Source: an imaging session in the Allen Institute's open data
# A drowsy visual cortex that seems to keep time

This mouse was shown a steady rhythm of gratings, and for most of the first half hour it hardly moved. Its pupil shrank to less than half its running size, and for several minutes it may have slept with its eyes open. Its visual cortex kept working. After each grating, about half the neurons paused together, then came back on just before the next grating could have reached them. When a grating was left out, a fifth of the neurons climbed steadily through the gap, as strongly in drowsiness as in running.

Both behaviours look like anticipation. Each is more simply explained as recovery from the previous stimulus, although its size depends strongly on context. Meanwhile, falling arousal pulled the layers apart. Compared with alert stillness, the input layer of primary visual cortex responded more in drowsiness, and the output layer below it lost about a third of its inferred firing.

## The circuit and the experiment

Primary visual cortex (V1) receives signals from the visual thalamus mainly in layer 4. Layer 2/3 passes them to other cortical areas, including the neighbouring lateromedial area (LM). Layer 5 carries much of the output to the rest of the brain. Layer 1, at the surface, holds scattered inhibitory neurons among incoming feedback fibres.

Two-photon imaging followed 2,163 cell bodies in V1 and LM of one four-month-old male mouse, 9.5 times a second for 73 minutes. Each area was sampled at about 50, 150, 300 and 400 µm, roughly layers 1, 2/3, 4 and 5. These layer names rest on depth, and the shallowest LM plane probably includes the top of layer 2. Excitatory and inhibitory neurons both carried the calcium indicator, a soma-targeted jGCaMP8s, and cannot be told apart. Activity is given as percentage change in fluorescence (ΔF/F), or as firing inferred from it.

The mouse had no task. Drifting gratings lasted 0.37 s, separated by 0.33 s of blank screen. For 27 minutes one standard grating was repeated 2,134 times. Four kinds of oddball interrupted it, 35 times each: a 45° rotation, a 90° rotation, a stationary grating and an omission. Before and after came mixed blocks with the same rhythm, in which 14 directions, the stationary grating and the omission were equally likely. After a fast sequence without gaps, a later block presented the standard at irregular intervals.

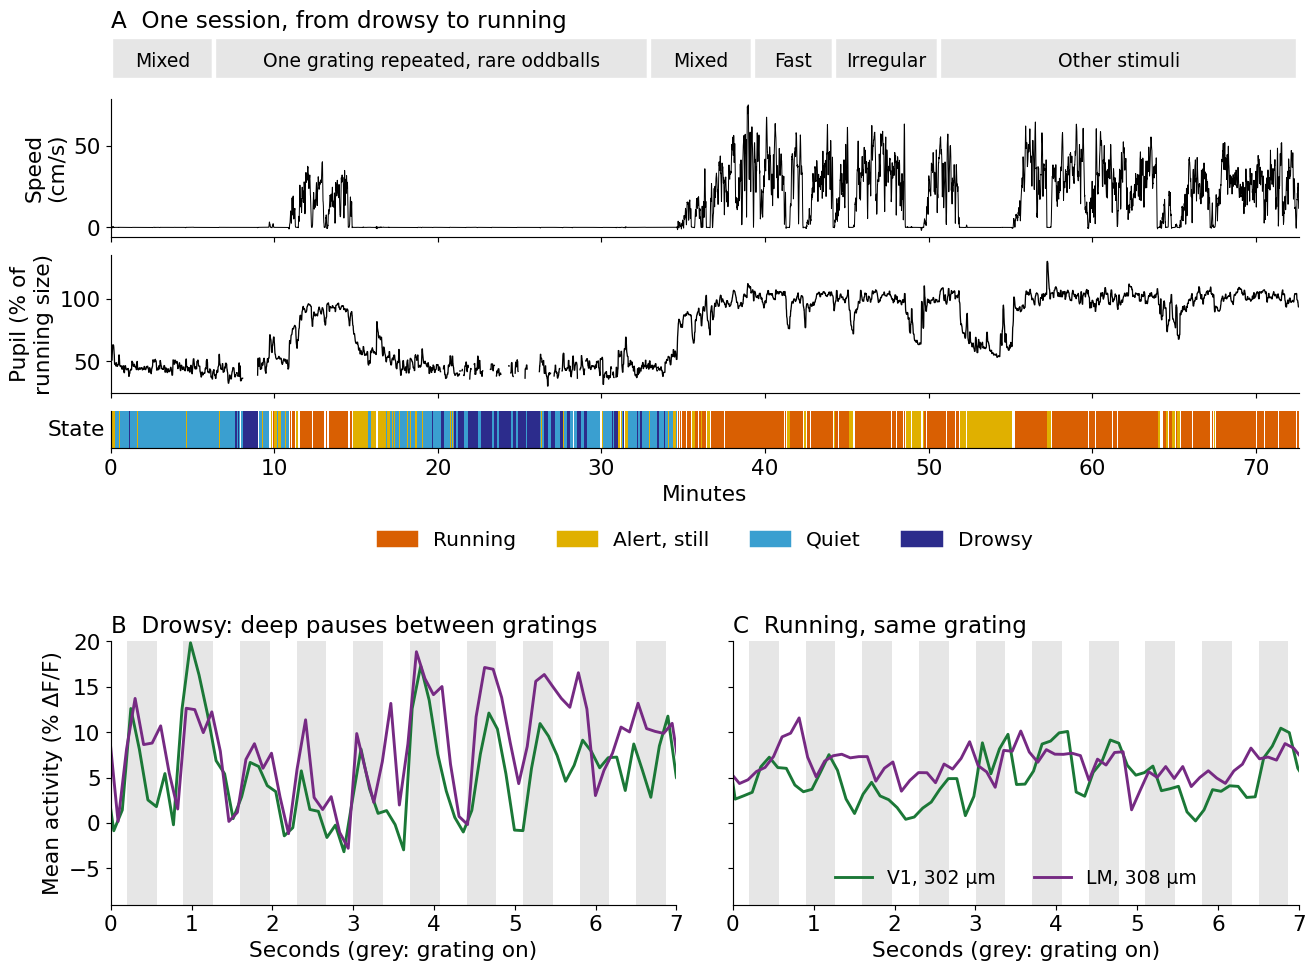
The mouse ran for 9% of the first 35 minutes and 76% of the remainder. It passed through four states: running (32 minutes); alert but still (11 minutes, pupil diameter 63% of its running size); quiet (18 minutes, 45%); and drowsy (7.5 minutes). In the drowsy state the eyelids stayed open, but the pupil, 40–45% of its running size when measurable, repeatedly escaped the eye tracker. That loss is what separates drowsy from quiet here. Head-fixed mice are known to sleep with open eyes (Turner and colleagues, eLife, 2020). Without an electroencephalogram, sleep here remains a guess. All four states occurred during the repeated grating, so the same cells met the same stimulus in each.

## 1. The resting cortex pauses after each grating and rebounds before the next

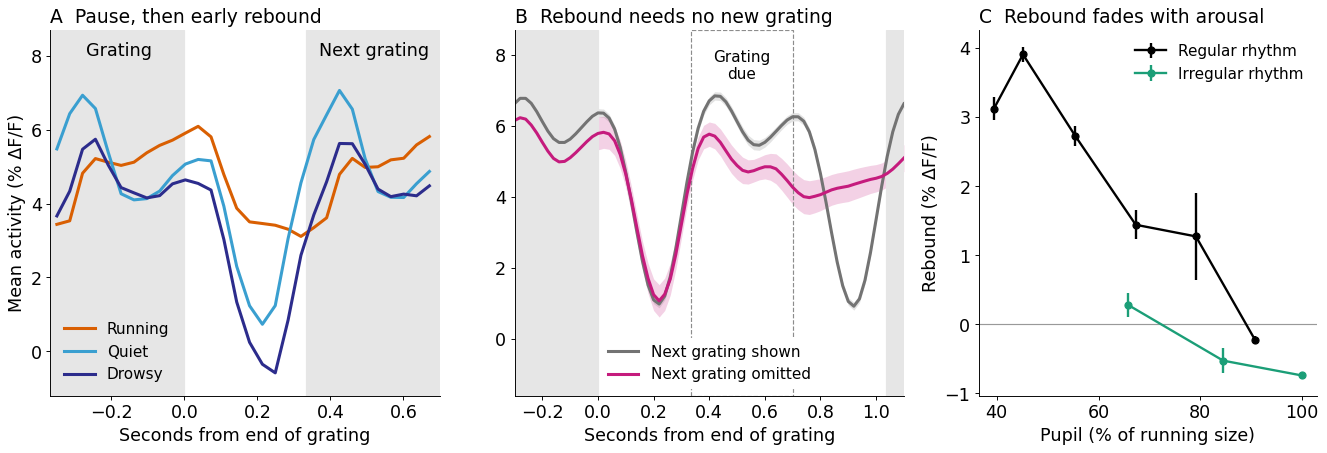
In the quiet mouse, mean activity stood at 5.0% when a grating ended. It fell to about 1% within 0.21 s and was back at 5.0% by the moment the next grating appeared. Over 200 cycles, the fall was reliable in 55% of cells, against 4% that did the opposite. The rebound was reliable in 54%, and in 73% of V1 layer 4. The population rebounded on nine cycles out of ten. During the pause, inferred firing in V1 layers 2/3 and 4 dropped to between a quarter and a third of its level during the grating.

The incoming grating cannot have caused this rise. Direction-specific signals emerged only about 0.1 s after a grating appeared, by which time the rebound was peaking. The cells also rebounded when the expected grating never came, by 3.4 percentage points (the figure shows this for the mixed blocks). Much of what looks like a brisk onset response is therefore an after-effect of the previous stimulus. The surrounding tissue shared the swing, but about 40% of cell bodies still showed it after that background was fully removed.

Two observations argue against anticipation. First, after an omission there was no ending and no pause, and the rise before the next scheduled grating was less than one point. Second, the rebound vanished as the mouse became aroused. It measured about 3 points in drowsiness, 3.9 in the quiet state, 2.4 in the alert state and −0.2 during running, although the rhythm was just as predictable.

Two others leave room for an effect of the rhythm. The rebound was absent over the session's first nine gratings and took a minute or two to develop, though the pupil was also shrinking then. At matched pupil size it was 1.4 points in the regular rhythm and 0.3 in the irregular one, which came later, between bouts of running. There the cells still paused, but recovered more slowly.

The probable mechanism is a network that is briefly silenced by the end of a stimulus and then springs back. Thalamic relay cells are known to fire rebound bursts after inhibition at low arousal, which would suit the prominence of layer 4. Mouse V1 also produces stimulus-evoked oscillations at 3–5 Hz (Einstein and colleagues, Journal of Neuroscience, 2017), although those were reported at both high and low arousal. My guess is that the 0.33 s gap happens to match the circuit's own recovery time, and that repetition strengthens the swing.

The most superficial cells might seem candidates for imposing the pause. In the aroused mouse, 21% of them in LM and 12% in V1 fired a brief burst about 0.2 s after a grating ended, compared with 1–2% in layer 2/3. But 11–16% of layer 5 cells did the same, and the superficial burst shrank to about a quarter of its size in drowsiness, when the pause was deepest.

## 2. A fifth of the cells ramp through a missing grating, even in drowsiness

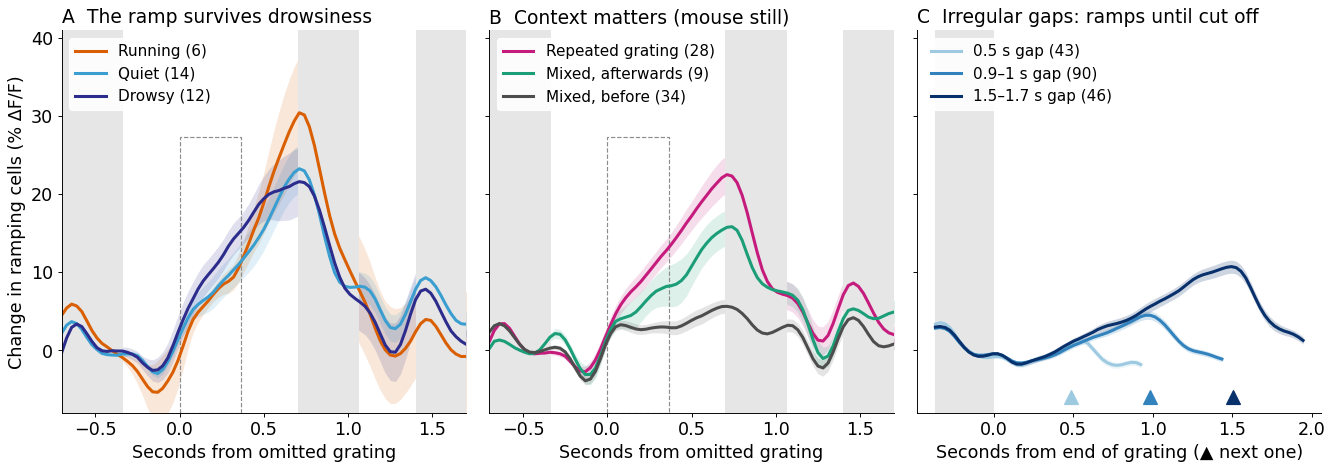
When the standard was omitted, 475 cells (22%) rose above their level in the preceding cycle, and 12% fell. At randomly chosen moments no more than two cells showed such a rise. The rising cells lay in every plane, making up 13–28% of each. Their average activity climbed smoothly past the time of the missing grating and collapsed when the next one arrived.

The clearest of these cells, chosen on half the omissions and measured on the other half, gained 18.5 points late in the gap. They gained 20 points on six omissions during mostly slow running, 17 in the quiet state and 19 in drowsiness. Neither movement nor alertness was needed. The change in the cell bodies was about seven times that in the surrounding tissue.

Context mattered. In the first mixed block, an identical gap raised only 3% of cells, and the ramping cells gained just 4 points. With the mouse running, they gained 20 points amid the repeated standard, 5 in the second mixed block and 3 in equally long gaps of the irregular block.

Yet the ramp did not require a predictable grating. With the mouse still, it reached 8 points in the irregular block. On nine still omissions in the second mixed block it reached 12, not clearly less than amid the standard. In both these later blocks, then, running cut the ramp by more than half, so state and time in the session may explain part of the apparent context effect. Omissions were also four times rarer amid the standard than in the mixed blocks.

In the irregular block the cells kept climbing for as long as 1.5 s, until a grating cut them off. They thus tracked the time since the last grating even when the next had no due time. This does not exclude an added, timed prediction in the regular rhythm.

These cells are probably held down by each grating and released in the blank, with a gain that depends on recent history. Other work has found omission ramps in VIP interneurons, a class that inhibits other inhibitory cells (Garrett and colleagues, eLife, 2020). A recent imaging study attributes ramps in passive mice to relaxation after the stimulus rather than prediction (Science Advances, 2026; PMC13496207). Here the ramping cells are too numerous, and too common in deep layers, to be VIP cells alone. Many are probably excitatory.

## 3. Falling arousal raises layer 4 and lowers layer 5

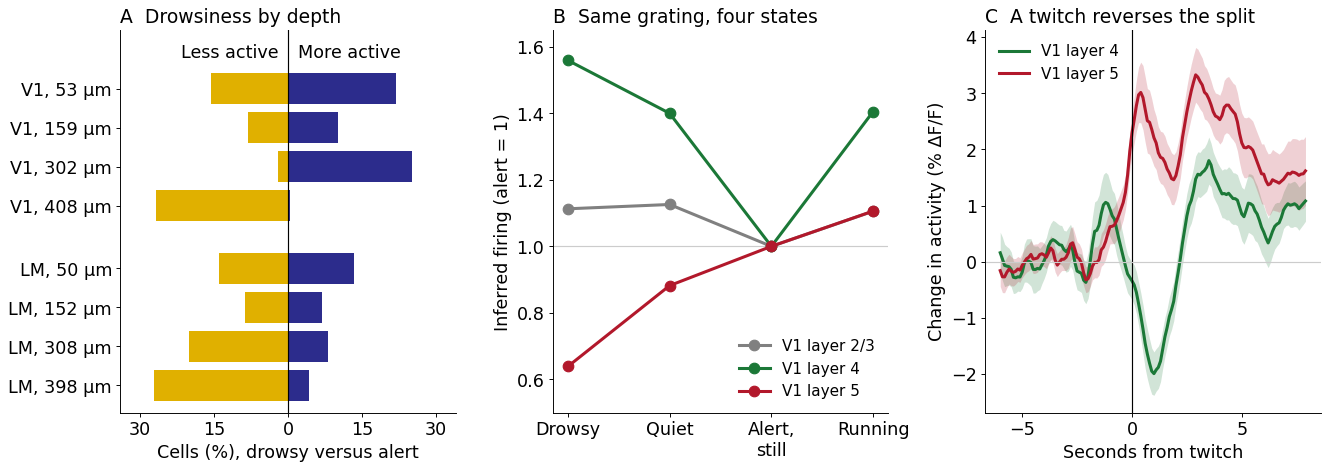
Averaged over all cells, inferred firing during the repeated grating differed by only a few percent between the alert and drowsy states, although mean ΔF/F fell by about a fifth. That average concealed opposite changes in two V1 planes only about 100 µm apart.

In layer 4, 25% of cells became more active in drowsiness and 2% less active. In layer 5, 27% became less active, and just one cell of 242 became more active. Chance would produce about 1% in all. Inferred firing rose 1.56-fold in layer 4 and fell to 0.64 of its alert level in layer 5. The split appeared separately in an early drowsy spell and in later ones, which argues against slow drift of the microscope. LM shared the deep decline, to 0.74, but showed no rise at 300 µm.

Layer 4 followed a U-shaped course. It was least active in the alert, still mouse, and about 1.4 times as active in both the quiet and the running states, so drowsiness itself added only about a tenth. Its gain from alert to drowsy was mainly a larger swing from pause to grating, which doubled from 3.2 to 6.3 points. Its average brightness above background did not increase, so the larger swing is more secure than a higher mean firing rate. Layer 5 also swung more with the stimulus. What it chiefly lost was the sustained activity that had bridged the gaps.

Cells also became more alike. The average correlation between two cells' trial-to-trial fluctuations rose from 0.016 during running to 0.074 in drowsiness. At least half of that rise was already present in the alert, still mouse.

A plausible explanation is that falling acetylcholine and noradrenaline withdraw steady excitation from layer 5, while a bursting thalamus delivers stronger volleys to layer 4. Neither was measured. Sleep also dilates cortical vessels, which can dim fluorescence at depth. Layer 5 cell bodies were a fifth dimmer in drowsiness, so part of their decline may be optical. Dimming would not readily explain the enlarged swings.

## 4. A twitch briefly reverses the split

During the long rest the mouse made 44 small, isolated movements of the wheel, after which the pupil widened by about 10% on average. Over the next two seconds V1 layer 5 gained 2.1 points and layer 4 lost 1.2. The deepest LM cells gained 1.5. The mean of all cells changed by only 0.1. Across cells, those most favoured by drowsiness tended to be those most suppressed by a twitch (correlation about −0.4). By three seconds layer 4 had joined the rise, and stood about 1.6 points above its starting level.

V1 layer 5 was already up by 0.9 points in the last 0.8 s before the twitch. But fainter movements of the wheel preceded about half the twitches. Timed from those, its early rise was smaller and not clearly different from that of layer 4. Before 13 clean starts of running, the whole population rose by about one point in the final second, but no single cell did so reliably.

The twitches are probably brief arousals, in which a signal excites deep cortex around the time of movement. Whether layer 5 leads the movement is unresolved. The face or body may move before the wheel does, and small movements of the brain cannot be excluded.

## 5. Running changes which cells are active

During the repeated grating, running raised total inferred firing by only 4% relative to wakeful rest. Yet 19% of cells became reliably more active and 21% less active, where chance would give about 1% in all. V1 layer 5 leaned towards excitation, with 35% of cells up and 8% down. V1 layer 2/3 leaned the other way, with 13% up and 25% down. Activity became concentrated: the busiest twentieth of the cells supplied 33% of all firing, up from 23% in the quiet state.

These preferences were stable. Each cell's change with running resembled its change in the irregular block, some 35 minutes later (correlation 0.65). The near balance was less general: running raised total firing by 10% in that block and by 27% in the second mixed block.

Tuned cells responded more strongly to their preferred direction during running. The gain was 1.3-fold against still periods of the same block and 1.5-fold against the first mixed block. In V1 layer 5 it was 1.5- to 2-fold. Such gain is well known, and is usually attributed to neuromodulators and disinhibition. Here it may come with stronger inhibition of weakly driven cells, which would explain why the total barely moved when only one grating was shown.

## 6. Oddballs evoke extra activity, largely in different cells for each kind

Basic visual coding was robust. Three quarters of the cells distinguished grating directions in the first mixed block, and the population identified which of 14 had been shown on 98% of held-out trials. The code from that block also identified all 23 drowsy trials of the second mixed block. During the long drowsy spells of the repeated block it did worse, identifying 13 of 20 rotated gratings and 54% of standards. That compares with 84% of standards when alert, and 7% by chance.

In the quiet or alert mouse, the two rotations and the stationary grating evoked mean activity of 7.5–7.9% as oddballs, against 5.5–5.7% in the mixed blocks. The excess appeared at every depth. It was largest in V1 layer 1 and in LM at 300 µm, a little over 3 points in each, and smallest in LM layer 2/3, at 0.8. The pattern of excess across cells was repeatable for each oddball (correlations 0.46–0.67) but only weakly shared between oddballs (0.14–0.23).

The stationary grating remained effective in drowsiness, evoking 8.0% against 4.4% for the standard. On seven running trials it evoked no more than it did in the later mixed block. Activity was generally higher in that block, so a loss during running is only a hint.

The excess thus mostly reflects what has changed, with about a third of its repeatable pattern common to different oddballs. It need not be a prediction error. Oddballs were four times rarer than their mixed-block counterparts, and mixed gratings partly adapt one another's inputs, so fresher synapses could account for much of it.

## 7. Adaptation levels off within minutes

The largest decline came at the very start. Mean activity during the session's first nine gratings was 14%. By the second minute it had settled at 5.6%, even though the direction kept changing. Fading novelty and falling arousal probably both contributed, and imaging itself began at the same moment.

The long repetition cost the cells that preferred the standard about a quarter of their response. In the quiet state, 144 such cells responded at 11.4% during its first minute or so and at 8.5% over the next few minutes. They then levelled off, and stood at 9.7% in the last five minutes. A single omitted grating did not restore their next response. During running the cost looked larger. At similar speeds, cells preferring the standard responded about 40% less amid the repetition than in the later, generally more active, mixed block.

In the still mouse, their response to that direction was 11.4% in the mixed block before the 2,134 repetitions and 11.4% in the one after. Cells preferring other directions gained about 13% between the same blocks, so a small lasting loss may be hidden.

This fits a moderate, largely reversible adjustment that builds over a minute or two, such as slow synaptic depression or recruited inhibition.

## What the session adds

This is one mouse, with one main drowsy period and one running spell during the repeated grating. Within those limits, it separates two signals that could each be mistaken for expectation. The fast rebound is shared by half the population and belongs to low arousal. The slow ramp is carried by a fifth of the cells, appears in every state and varies with stimulus history. Both seem to be set going by the end of the last stimulus. Showing this resting circuit different gap lengths would test whether either also carries knowledge of the next one.

